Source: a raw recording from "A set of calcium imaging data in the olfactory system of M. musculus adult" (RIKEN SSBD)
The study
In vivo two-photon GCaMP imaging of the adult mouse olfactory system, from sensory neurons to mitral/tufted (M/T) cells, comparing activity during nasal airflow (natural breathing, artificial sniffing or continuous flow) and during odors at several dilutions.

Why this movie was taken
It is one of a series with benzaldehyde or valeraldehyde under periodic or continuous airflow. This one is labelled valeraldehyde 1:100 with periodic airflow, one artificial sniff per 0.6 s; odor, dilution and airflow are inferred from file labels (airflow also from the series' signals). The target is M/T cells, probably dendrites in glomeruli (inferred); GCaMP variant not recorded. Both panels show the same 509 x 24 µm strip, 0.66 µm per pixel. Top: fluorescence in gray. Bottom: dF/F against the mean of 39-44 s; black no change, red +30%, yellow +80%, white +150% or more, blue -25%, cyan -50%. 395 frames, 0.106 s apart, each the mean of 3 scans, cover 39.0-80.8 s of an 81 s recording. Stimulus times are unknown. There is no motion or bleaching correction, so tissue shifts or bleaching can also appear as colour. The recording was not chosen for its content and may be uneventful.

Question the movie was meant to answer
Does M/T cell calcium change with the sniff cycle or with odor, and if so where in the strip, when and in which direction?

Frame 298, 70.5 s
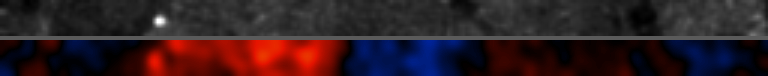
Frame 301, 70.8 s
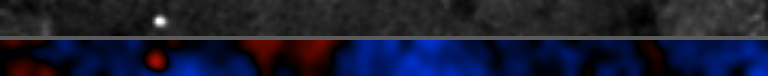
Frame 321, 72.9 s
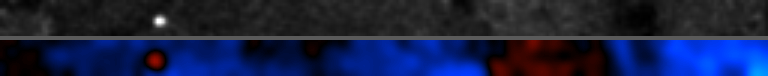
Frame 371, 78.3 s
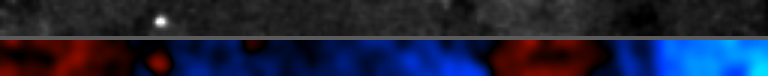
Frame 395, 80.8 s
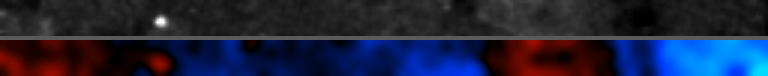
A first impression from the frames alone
When the sniff rhythm stops, adjacent zones shift in opposite directions and hold. Seen: after about 72.7 s dendrites beyond the gap fall smoothly (time constant about 0.35 s) to about 35% below their mean. The neighbouring patch climbs over nearly a second to about +20%, then fades to about +8%. Both changes have sharp borders, and the notes report the same sites and directions in a repeat recording. Known: air pressure can excite sensory neurons, and inhaled clean air can suppress some M/T cells. Inference: airflow sets a tonic, glomerulus-specific level, excitatory in one zone and net inhibitory in the next, in addition to the cyclic swing. The slow rise and partial fade look like release from inhibition followed by adaptation, not simple loss of input.

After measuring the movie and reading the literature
Stopping nasal airflow silences one zone, raises another
When the artificial airflow appears to stop, calcium in one zone of a mouse olfactory bulb drops in all 6 recordings examined, while a neighbouring patch rises sharply in only the 2 valeraldehyde recordings; after benzaldehyde it falls in 2 and drifts upward, starting before the stop, in 2.

First, what could not be tested: there is no airflow trace, no flow-off without a preceding odor, no calcium-insensitive channel and no block of inhibition. Everything about cause is inference.

What is seen is solid. When the sniff rhythm ends near 72.7 s, calcium beyond the dark gap falls with a 0.39 s time constant to below every earlier sniff trough. The neighbouring patch climbs within about 0.65 s above every earlier sniff peak, then partly fades. Reader and colour panel agree on size; the gray panel gives larger percentages because offset matters. The sign flips over about 10 um. The steps of 0.44 exceed the largest baseline steps of 0.02 and 0.07, and appear in all row bands and all sampled pixels, so averaging did not make them. Fine structure does change in the zones that respond (correlation 0.73 and 0.86), but the steady middle zone keeps 0.91-0.97 in 6/6 movies, which argues against a field-wide focus change. The pattern is wider than two neighbours: the left zones rise too and another zone falls.

Across movies the two halves part. The fall beyond the gap occurs in 6/6, including 2/2 under continuous flow. Inference: air is shut off and this zone loses tonic airflow drive. That is ordinary: in rats most air-sensitive mitral cells are silent without nasal flow (PMC3027679).

The rise locked to the stop occurs in 2/6, both valeraldehyde trials. In 2/6, benzaldehyde with sniffing, the patch had entered a large delayed excitation from about 67 s and fell with flow-off to 7-10% below baseline, with no frame between 73.6 and 79 s above the baseline 90th percentile. In 2/6, continuous flow, it began climbing one to two seconds before the stop. A fixed, net inhibitory airflow level for this patch is therefore not established. In valeraldehyde trials the patch sat at its usual mean and then exceeded all sniff peaks, so release from suppression is the simplest reading there. Clean-air suppression of some tufted cells is known (PMC6597857); a sustained rise at flow-off was not found in what I read.

The difference between odors invites a history-dependent account, but it rests on two trials against two in apparently one animal and one strip, with trial order and a small field shift confounded. Masking by the earlier excitation is not excluded. The fade cannot be called adaptation: it reaches +19% in one trial and +31% in its repeat. The probable source paper could not be read and may plot this epoch.

Verdict: the observation is real and repeats in its matched trial; the excitatory half is general here and known in kind; the inhibitory half is conditional. Flow-off without odor would decide it.

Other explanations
1) Fixed glomerulus-specific tonic level, inhibitory in P (first reader). For: 2/2 valeraldehyde trials. Against: 2/2 benzaldehyde periodic trials fall to or below baseline; 2/2 continuous trials start early. A strong preceding excitation and its after-suppression could mask a rise, so not excluded: about 20%.
2) Post-odor rebound in P coinciding with flow-off. For: P has late events at about 65, 67, 71 and 79.5 s after benzaldehyde. Against in valeraldehyde: flat for seconds, then a step within about 0.6 s of the last sniff in 2/2. About 20% there; likely for the continuous-flow climb.
3) Focus or movement. For: high-pass correlation falls in P (0.58-0.80) and Z (0.78-0.93). Against: C keeps 0.91-0.97 in 6/6, shift at most 0.4 px, narrow sign border, P changes sign between conditions while Z does not. About 4%.
4) Laser, bleaching or offset. Against: opposite signs and a steady C. Under 2%; offset does change the percentages.
5) Switch to steady flow rather than off. Against: continuous trials change too. About 5%.
6) Adaptation as the cause of the fade: inseparable from post-odor decay; fade to +19% in movie 79 but only +31% in 78.

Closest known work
NEAREST OPENED: PMC3027679 (opened), Courtiol 2011, rat double tracheotomy, odor-free nasal airflow ON against OFF. Same: 12/45 M/T cells are air-sensitive and 75% of those silent without flow; it cites continuous firing under continuous flow. Covers zone Z's fall. Left as new: simultaneous opposite steps in adjacent zones in 2/6 movies, and a sign in P that differs between valeraldehyde and benzaldehyde periodic trials (2 against 2).
PMC6597857 (opened in part): clean-air inhalation phasically suppresses some M/T cells (21/231 superficial tufted, 2/89 mitral). Differs: single inhalations; no tonic rise at flow-off in the passages read.
PMC13116878 (opened in part): basal glomerular calcium partly airflow-driven; nostril plug lowers it. Differs: awake, no fast dynamics.
PMC7378796 (opened in part): sniff-locked M/T activity; no flow-off test in passages read.
PMC3432043 and PMC5179112 (opened in part): respiration-linked activity; no flow-off result in passages read.
PMC5719977 (opened): history-dependent mitral odor coding; searched words gave no match, so not used.
Iwata 2017: not openable.

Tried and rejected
Focus, motion, splicing, saturation and row averaging as the cause. Loss of sniff peaks alone for Z: it goes below all troughs and falls without sniffs. Opposite sniff phase: P only leads Z by about 100 ms in 4/4 periodic movies, not antiphase in a 600 ms cycle. Steady flow instead of off: disfavoured. Fixed inhibitory sign in P: not supported by benzaldehyde periodic trials. L and A rising as a general rule: not held, A stays near -0.55 to -0.60 after benzaldehyde periodic trials. All ten literature searches used; none returned a history-dependent flow-off response in what I read.

